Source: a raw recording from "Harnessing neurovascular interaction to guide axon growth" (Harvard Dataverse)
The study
The authors grow microvessels from human brain endothelial cells (hCMEC/D3, unlabelled) and GFP-labelled human brain pericytes in a collagen/hyaluronan gel inside a microfluidic device. This assay tests their barrier; no neurons or axons are described in it.

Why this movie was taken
It is one of many raw recordings, made at several stage positions per device, with or without 10 U/mL thrombin. Here the file name is read as a gel grown without flow, perfused at 1 µL/min; no thrombin is named. Day 5 of culture, per the paper. 4-kDa FITC-dextran is perfused through the gel, outside the vessels. Grey is one 488 nm channel holding both GFP (bright cells) and dextran (diffuse); cells or lumens that exclude dye look dark. Single confocal plane, 61 frames, 60 s apart, 0 to 60 min; 0.82 µm per pixel, field about 630 µm wide. Time 0 is frame 1; when perfusion began is unrecorded. One fixed contrast, gamma 0.7, smoothed, not registered: drift can move cells or take them out of the plane. Abrupt view changes at frames 4, 7 and 57 are inferred sample or focus shifts. The field need not contain a lumen.

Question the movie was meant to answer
How does dextran fluorescence change over time in the gel and inside any vessel lumens in this plane?

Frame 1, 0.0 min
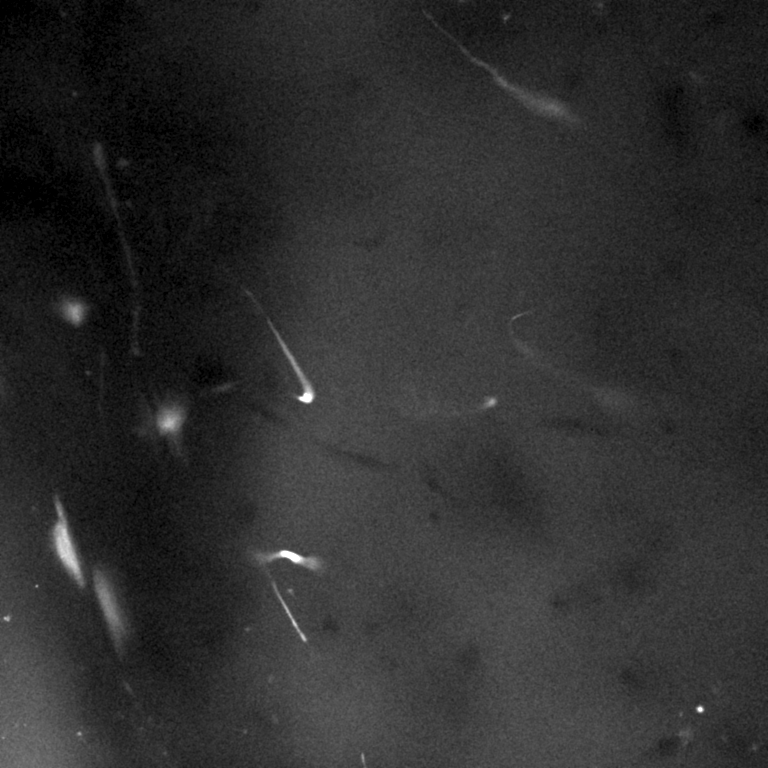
Human brain endothelial cells and pericytes share a collagen/hyaluronan gel here, a reduced model of the blood-brain barrier. In brain capillaries, endothelial tight junctions restrict passage between cells, while pericytes grip the outer wall and help mature it. The dextran, small enough to diffuse readily through hydrated gel, is supplied outside the vessels, so the test runs inward: a tight wall should keep a lumen dark while the surrounding gel brightens, and a leaky one should let it fill.

Dextran already occupies much of the gel, so this is not a dye-free baseline, and it is uneven. It is strongest in a bright region just beyond two spindle pericytes, and falls by more than half across the open gel toward the far side, so dye may be arriving from the spindles' side. GFP pericytes are sparse and mostly spread as spindles with long, thin processes; one is stellate, and rounder or blurred bodies probably lie partly out of plane. Several lie in or beside a broad, dye-poor band, which separates that bright region from the open gel. The band could be a vessel whose wall excludes dextran, but no sharp wall is visible, and uneven depth or gel not yet reached by dye would look similar. Smaller dark streaks and patches are probably unlabelled endothelial cells or narrow cords excluding dye. One frame cannot establish barrier function.

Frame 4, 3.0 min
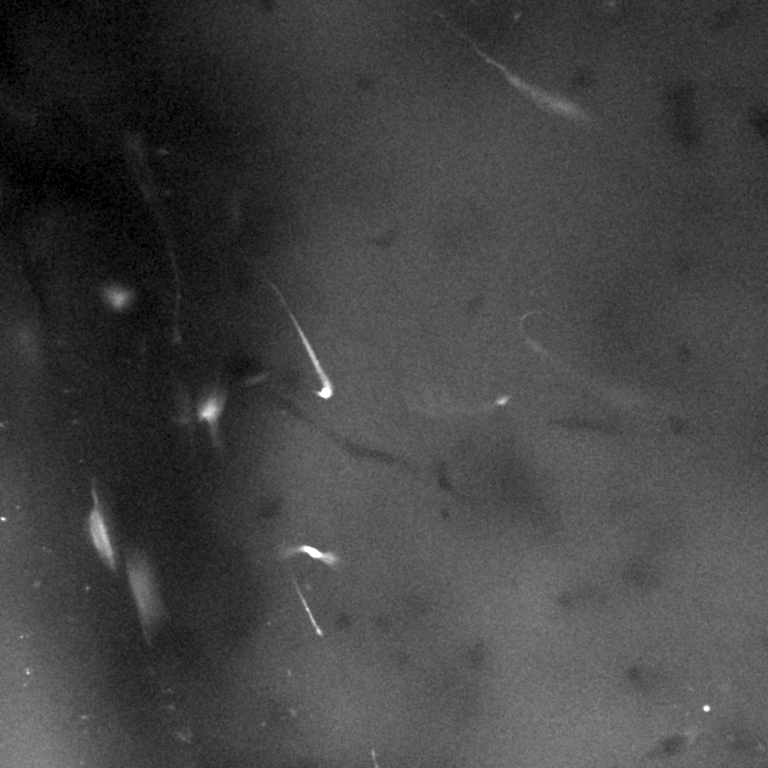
Dextran is loading the gel, and the loading is accelerating: signal in the open gel rises by about a third over the first two minutes and by about half again in the third. That last step coincides with a shift in view, but two other positions in the same device, which hardly moved, also brightened sharply then, so most of it is probably a real surge of dye. The dye-poor band nearly doubles its signal over the three minutes, much as the gel does, while staying far dimmer. Dye signal therefore gains there in proportion, which argues neither for a seal nor for delayed entry. Narrow, probably endothelial, profiles stand out darker, as expected if intact cells exclude dextran.

The pericytes did not migrate. They stay almost still until 2 min, then are displaced together within one minute, away from the bright region: by roughly 30–35 µm in the band, 15 µm at its margin and 5–8 µm at the far side. That gradient means the gel was strained, as if pushed inward from the bright side. Other positions shifted about 5 µm the same way in the same minute, so a device-wide pulse of perfusion pressure is the likely cause. A neighbouring spindle blurs as the stellate cell sharpens, so focus changed too.

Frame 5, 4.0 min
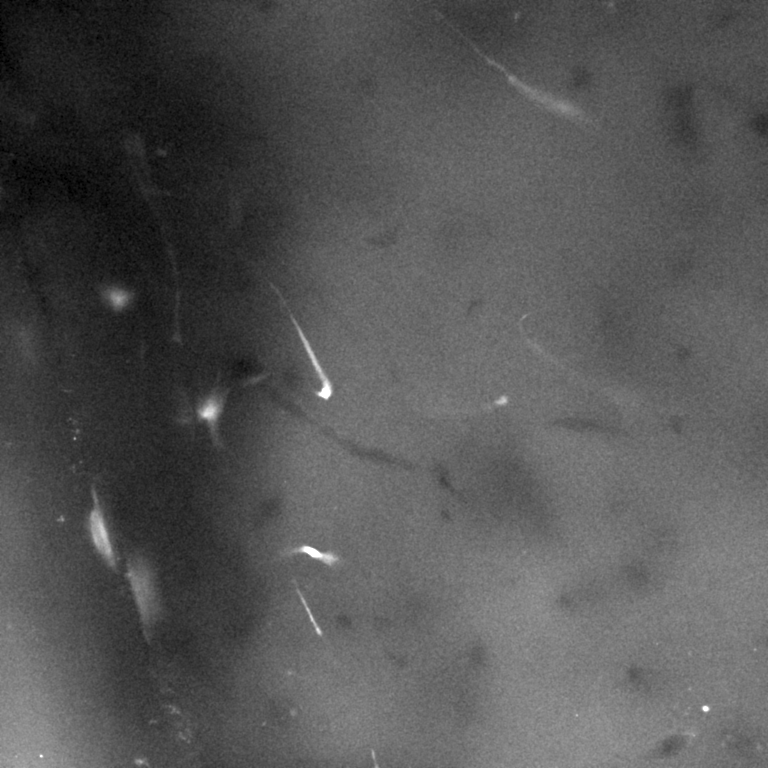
Dextran is loading the gel at its fastest so far: the open gel gains about 40% in this minute. Because the pericytes hold position to within a micrometre or so, the brightening cannot be blamed on another shift. The dye-poor band gains a little over 40% too, so although its absolute rise is small it keeps the same fraction of the gel's signal, just over a quarter. Its graded margins brighten in step and do not move inward. A slow diffusion front or a leaking wall would instead make the band lag and then catch up, so a fixed partial exclusion, rapid exchange with a dye-poor fluid or a depth effect fits better.

A thin dark strand, well over 100 µm long and reaching toward the stellate pericyte, reads as continuous against the brighter gel. It is probably an endothelial cord or process excluding dextran, but no lumen is resolved. Small changes in pericyte processes fit slight focus drift better than growth or retraction. In the bright region beyond the spindle pericytes, specks change position from minute to minute while the cells stay put, so that region may be moving fluid, not gel.

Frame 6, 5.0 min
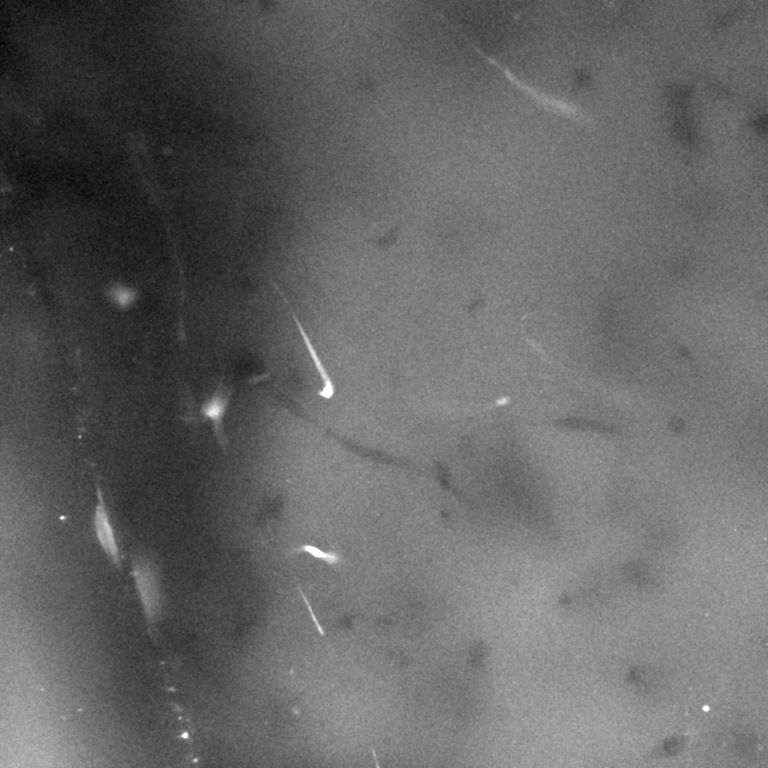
Dextran loading is still fast: the open gel gains about a quarter in this minute. The dye-poor band gains about 40%, slightly more in proportion, yet still carries only about a third of the gel's signal. Its dimness is therefore not simply slow filling, because what reaches the gel is matched in the band within a minute.

The gel creeps on in the direction of the first push. Pericytes in the band move together by about 4–5 µm and those at its margin by 2 µm, while the far side barely moves, so the strain was still building, not relaxing. A fading pericyte process and crisper dark, probably endothelial, profiles suggest slight refocusing too.

Bright specks now form a beaded row in line with the two spindle pericytes, extending beyond both ends. The row keeps its place beside the cells, while specks in the bright region beyond it are replaced every minute. The row probably marks an edge of the gel facing moving, dextran-rich fluid, with particles caught on it and pericytes lying along it. A vessel wall would look similar, but no lining is resolved on the opposite, graded margin.

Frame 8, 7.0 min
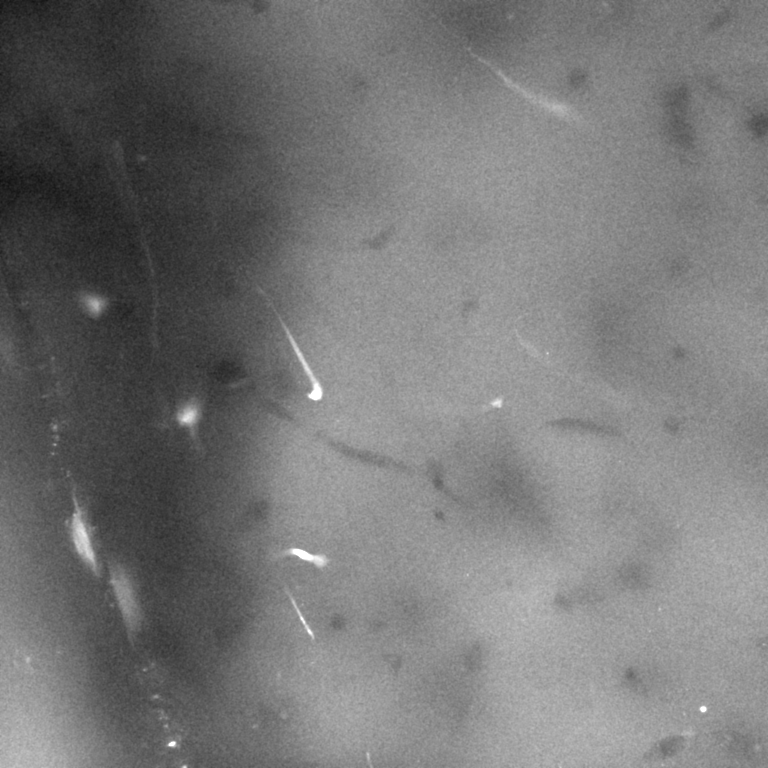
The gel recoiled. Between 5 and 6 min pericytes in the dye-poor band moved back about 20 µm together, those at its margin 9 µm and far ones 3–4 µm, opposite to the push at 2–3 min and with the same gradient. Over half the displacement was recovered in one minute, as expected of an elastic gel when pressure falls; nearly all cells then held within 2 µm. The likely cause is a pressure change in the perfusion, since another position in the device recoiled by about 4 µm at nearly the same time, and migration could not carry all cells together.

Dextran loading now slows: the open gel gains about 14% during the recoil and 6% from 6 to 7 min, with cells nearly stationary. The band gains about 7% in that last minute, so it keeps pace in proportion and a fixed deficit persists. The early dye gradient across the open gel has nearly flattened, so supply has spread through this field.

The beaded row travelled with the spindle pericytes, so its particles are probably held on the same surface, while specks in the bright region beyond come and go each minute. This supports a physical boundary between gel and fluid there, but not an endothelial seal.

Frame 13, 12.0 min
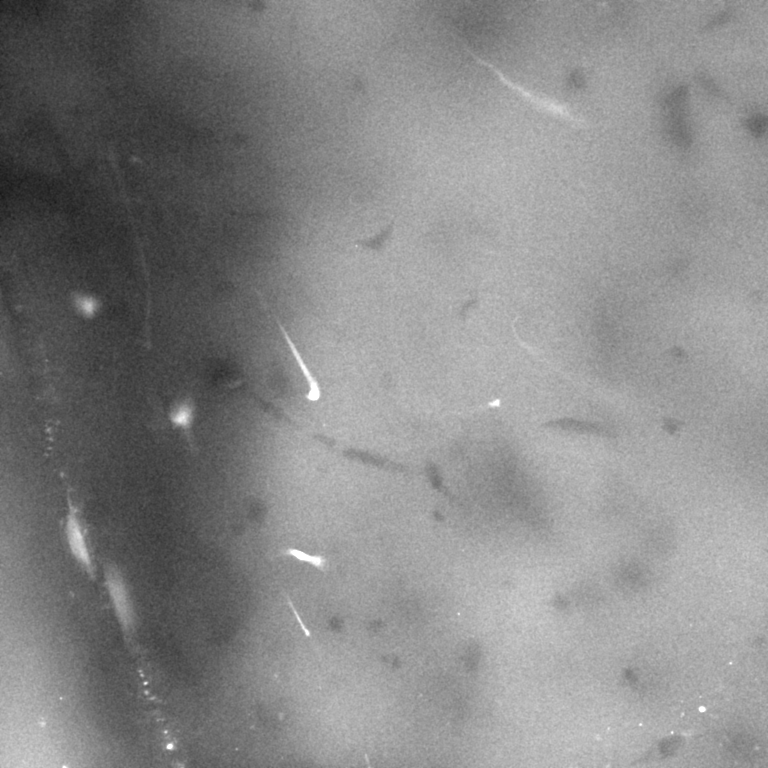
Dextran is still loading, now slowly and without a jump: over five minutes the open gel gains about 18%, and so does the dye-poor band, with its margins fixed. Diffusion alone should already have evened out a band this size: 4-kDa dextran diffuses at about 150 µm² per second in water (PMC3821608), enough for roughly 200–300 µm in five minutes unless the gel slows it strongly. A constant ratio therefore argues against gel simply not yet reached, and against a slow leak, which would narrow the gap. A fixed depth effect, stable partial exclusion or a fast-exchanging dye-free fluid remains possible.

The gel goes on recoiling: pericytes in the band move back together by another 4–6 µm, those at its margin by 2 µm and far ones by about 1 µm. Slow viscoelastic relaxation therefore follows the fast recoil.

The dark, probably endothelial strand looks segmented, while other dark profiles sharpen, consistent with slight tilt or refocusing. The beads along the spindle pericytes stay put, whereas loose clumps in the bright region beyond them are new in every frame. That contrast strengthens the reading of gel edge beside moving fluid. No filling lumen is resolved.

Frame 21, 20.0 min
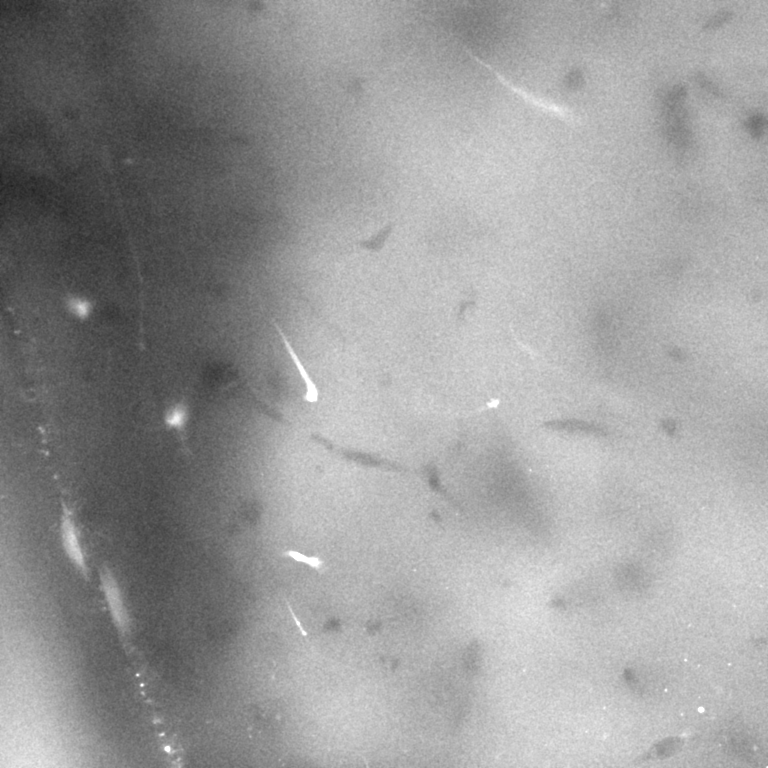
Dextran loads the gel gradually, and the dye-poor band follows in proportion: both gain about 20% in eight minutes. The absolute difference widens only because everything brightens; the band still carries about 30% of the gel's signal. Slow entry would narrow that gap and tight exclusion would deepen it, so neither is seen. A depth effect that scales the signal down, a stable partial exclusion or a fast dye-free sink fits better. With no sharp endothelial wall or resolved lumen, this is not evidence of a tight barrier.

Pericytes in the band are carried back another 4–6 µm together, and those at its margin about 3 µm. They now lie within about 4 µm of where they were before the push, so the gel has recovered almost elastically.

In the bright region beyond the beaded row, a large clump appears in one frame, at 13 min, and scattered fragments at 15 min, each gone a minute later. They are probably debris or dye aggregates carried past in the perfusate. The beads in the row keep their places, consistent with particles caught on a surface. The dark, probably endothelial strand stays as dark relative to its gel as before, so it still excludes dextran.

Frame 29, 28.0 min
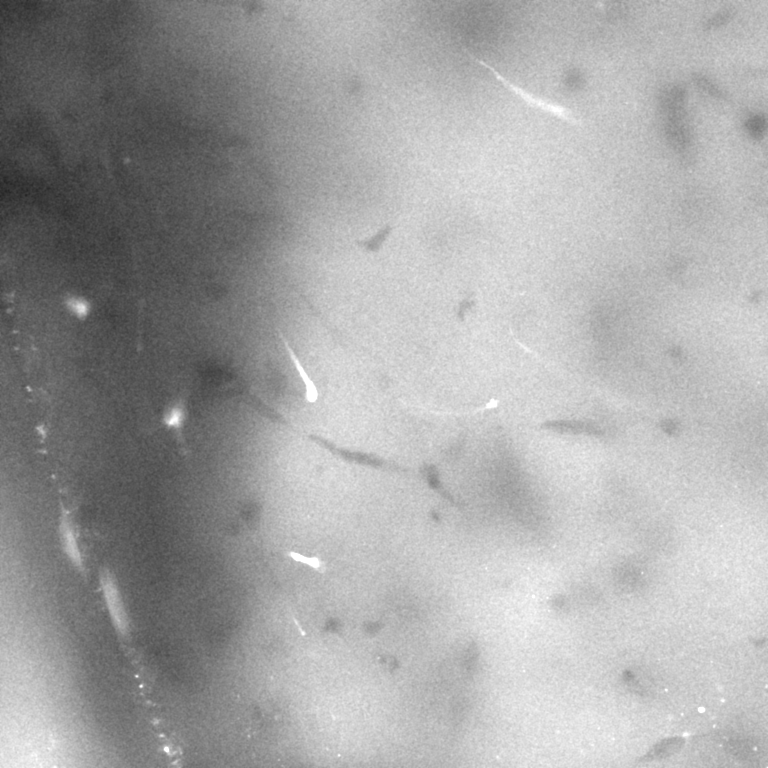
The gel has nearly settled mechanically while dextran keeps loading it. Pericytes in and beside the dye-poor band shift by only about 1–2 µm over eight minutes, so the recoil has largely finished. The open gel and the band each brighten by about 10%, without a jump, and the margins stay put. The deficit is therefore a constant fraction in a still gel, which fits a fixed depth effect, stable partial exclusion or a fast dye-free sink better than late arrival. The margins are soft and no endothelial wall or lumen is resolved.

The small pericyte's long, curved process is slightly clearer, and another faint process is traceable farther, while the spindle at the band's margin appears to shorten from its tip, from about 70 to 60 µm, and the short spindle nearby from about 30 to 20 µm. A second thin dark strand begins to emerge beside the first of these. These opposing changes suggest slow refocusing through tilted cells more than outgrowth and retraction. The established strand stays dark and crisp, consistent with intact cells excluding dextran, though that alone does not test a barrier. More beads show at one end of the row, either newly trapped particles or ones brought into focus.

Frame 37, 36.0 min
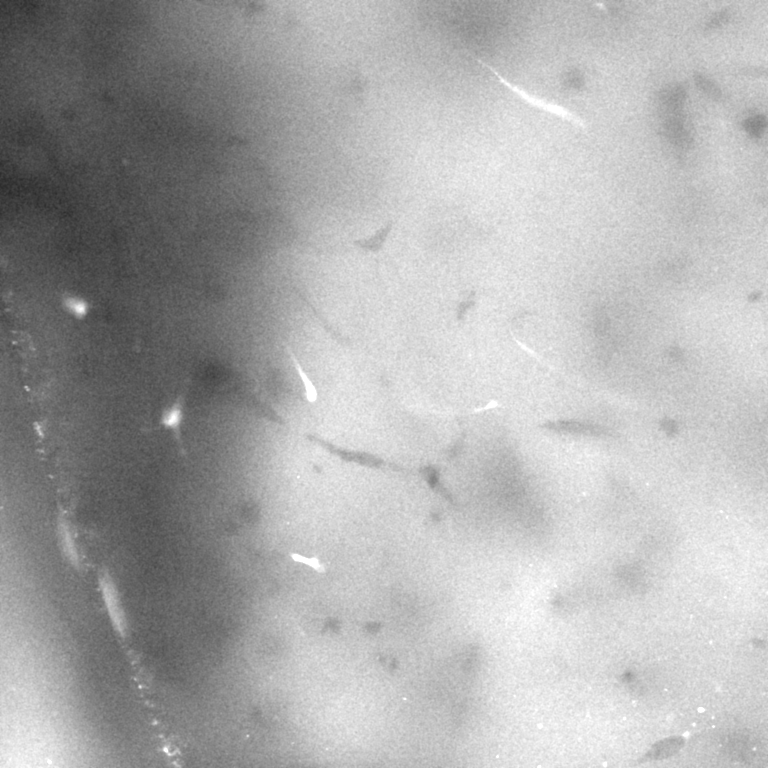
Dextran loading is levelling off: the open gel brightens by about 8% over eight minutes and the dye-poor band by about 6%, with fixed, graded margins. In open gel, 4-kDa dextran could by now have diffused across most of the field, so late arrival is a poor explanation for the deficit. A fixed depth effect, stable partial exclusion or a dye-free sink could maintain it. No endothelial wall or filling lumen is resolved.

Mechanically the gel is almost quiet, with pericytes in the band carried only 1–2 µm. The small pericyte's curved process becomes clearer, as do the stellate cell's processes and the second thin dark strand. Meanwhile the spindle at the band's margin appears to shorten from about 60 to 45 µm, and the short spindle nearby fades almost completely. Two pericytes at another position in the same device also shorten in view during these minutes. Such opposite changes, shared between positions, point to slow focal drift better than to local cell remodelling, although retraction of single processes cannot be excluded.

The beads at the far end of the row persist, so the particles that appeared there seem to be held on the edge.

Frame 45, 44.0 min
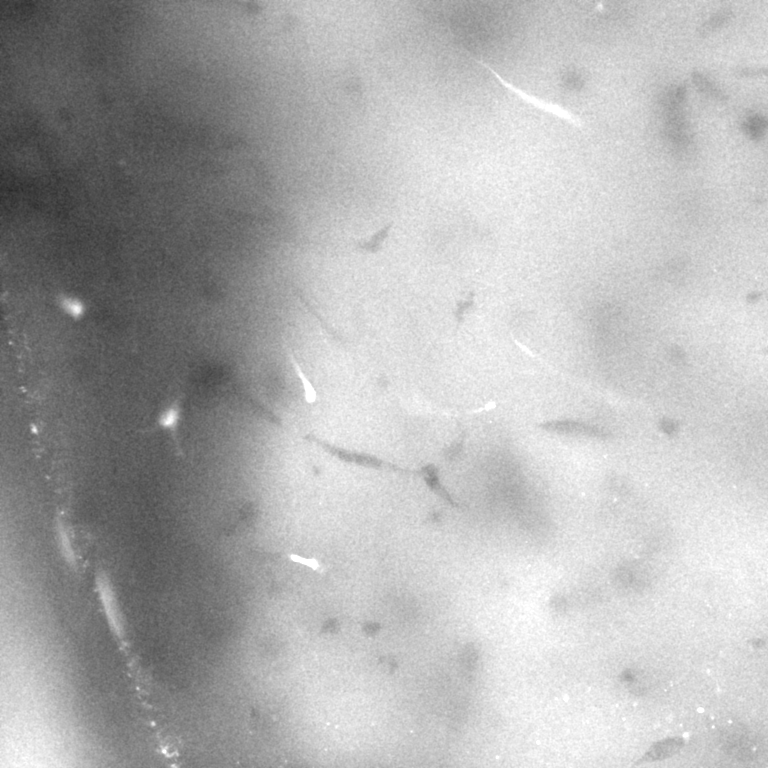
Dextran is close to a steady distribution: over eight minutes the open gel and the dye-poor band each gain only about 3–4%, and the soft margins stay in place. The band has kept about 30% of the gel's signal throughout loading. A deficit held this constant needs stable exclusion or rapid removal of dye, or a fixed depth effect, and this plane cannot separate them. No endothelial wall or filling lumen is resolved.

The gel is not fully at rest. Pericytes in the band and the beaded row are carried together by about 2–3 µm with far cells moving less, so the same gradient persists without a new step.

The small pericyte's curved process stays as clear as before and a neighbour's long process can be followed farther, while the shortened spindle at the band's margin hardly changes. Pericyte shape is therefore nearly steady, which gives no support to continuing retraction. The dark, probably endothelial strand still excludes dextran, at about four-fifths of the brightness of its surrounding gel as before, with no sign of breakdown.

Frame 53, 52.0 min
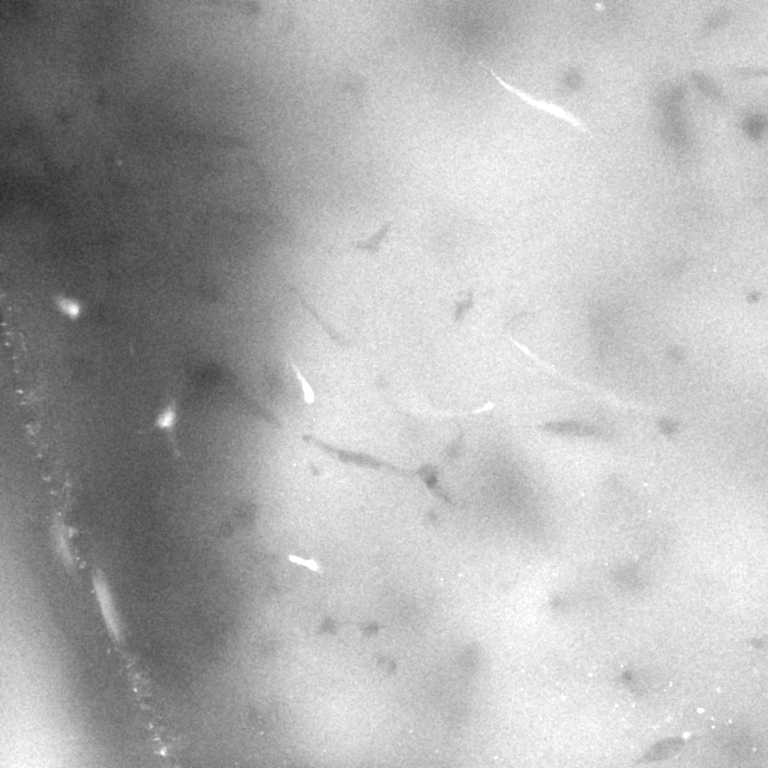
Dextran is now essentially at plateau: over eight minutes neither the open gel nor the dye-poor band changes clearly, and the band's margins stay graded. Supply and loss are probably near balance, but a stable deficit still cannot tell partial exclusion or a dye-free sink from a fixed depth effect. No lumen is resolved, so endothelial tightness remains untested here.

Slow gel creep continues, carrying pericytes in the band about 2–3 µm together, with no abrupt step. The small pericyte's curved process holds its contrast and its neighbour's long process can be followed farther, while the marginal spindle shortens slightly more in view and the near end of the dark, probably endothelial strand fades a little. These opposing changes again favour focal drift over remodelling.

Within the beaded row, one bright bead fades, others appear beside the spindle pericyte, and the cluster at the other end thins. Most beads nevertheless stay from one minute to the next, while specks in the fluid beyond never do, so the row looks like a surface that holds particles and occasionally gains or loses them.

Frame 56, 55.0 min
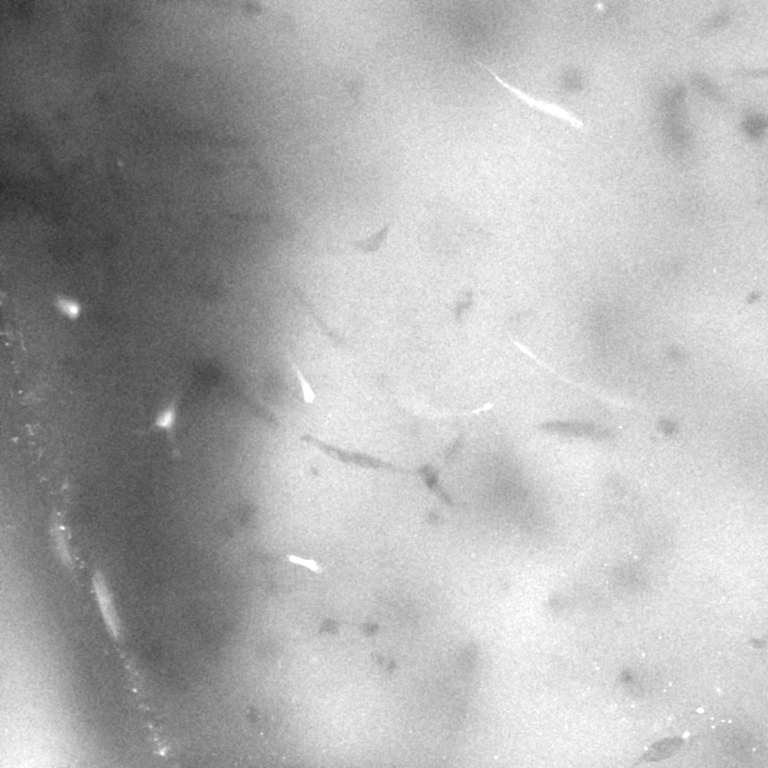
The system stays close to its plateau: neither the open gel nor the dye-poor band loads visibly with dextran over these three minutes, and the graded margins hold. Supply and loss still look nearly balanced, but this adds no test of an endothelial wall, because no lumen is resolved.

The gel is mechanically quiet. Pericytes in the band stay within about 1 µm, so creep has paused or is too slow to measure over this interval. Against those stationary cells, some specks along the beaded row keep rearranging: the blob beside the spindle pericyte gives way to a compact bead lying over the cell, and others farther along the row dim. In the bright region beyond the row, isolated specks appear for a single frame, as expected of particles carried in fluid. Some row particles are therefore probably loosely held at the fluid-facing edge, although individual beads cannot be tracked reliably at one-minute spacing.

The dark, probably endothelial strand still excludes dextran. Slight fading of a second thin dark profile and of one pericyte process fits continuing focal drift.

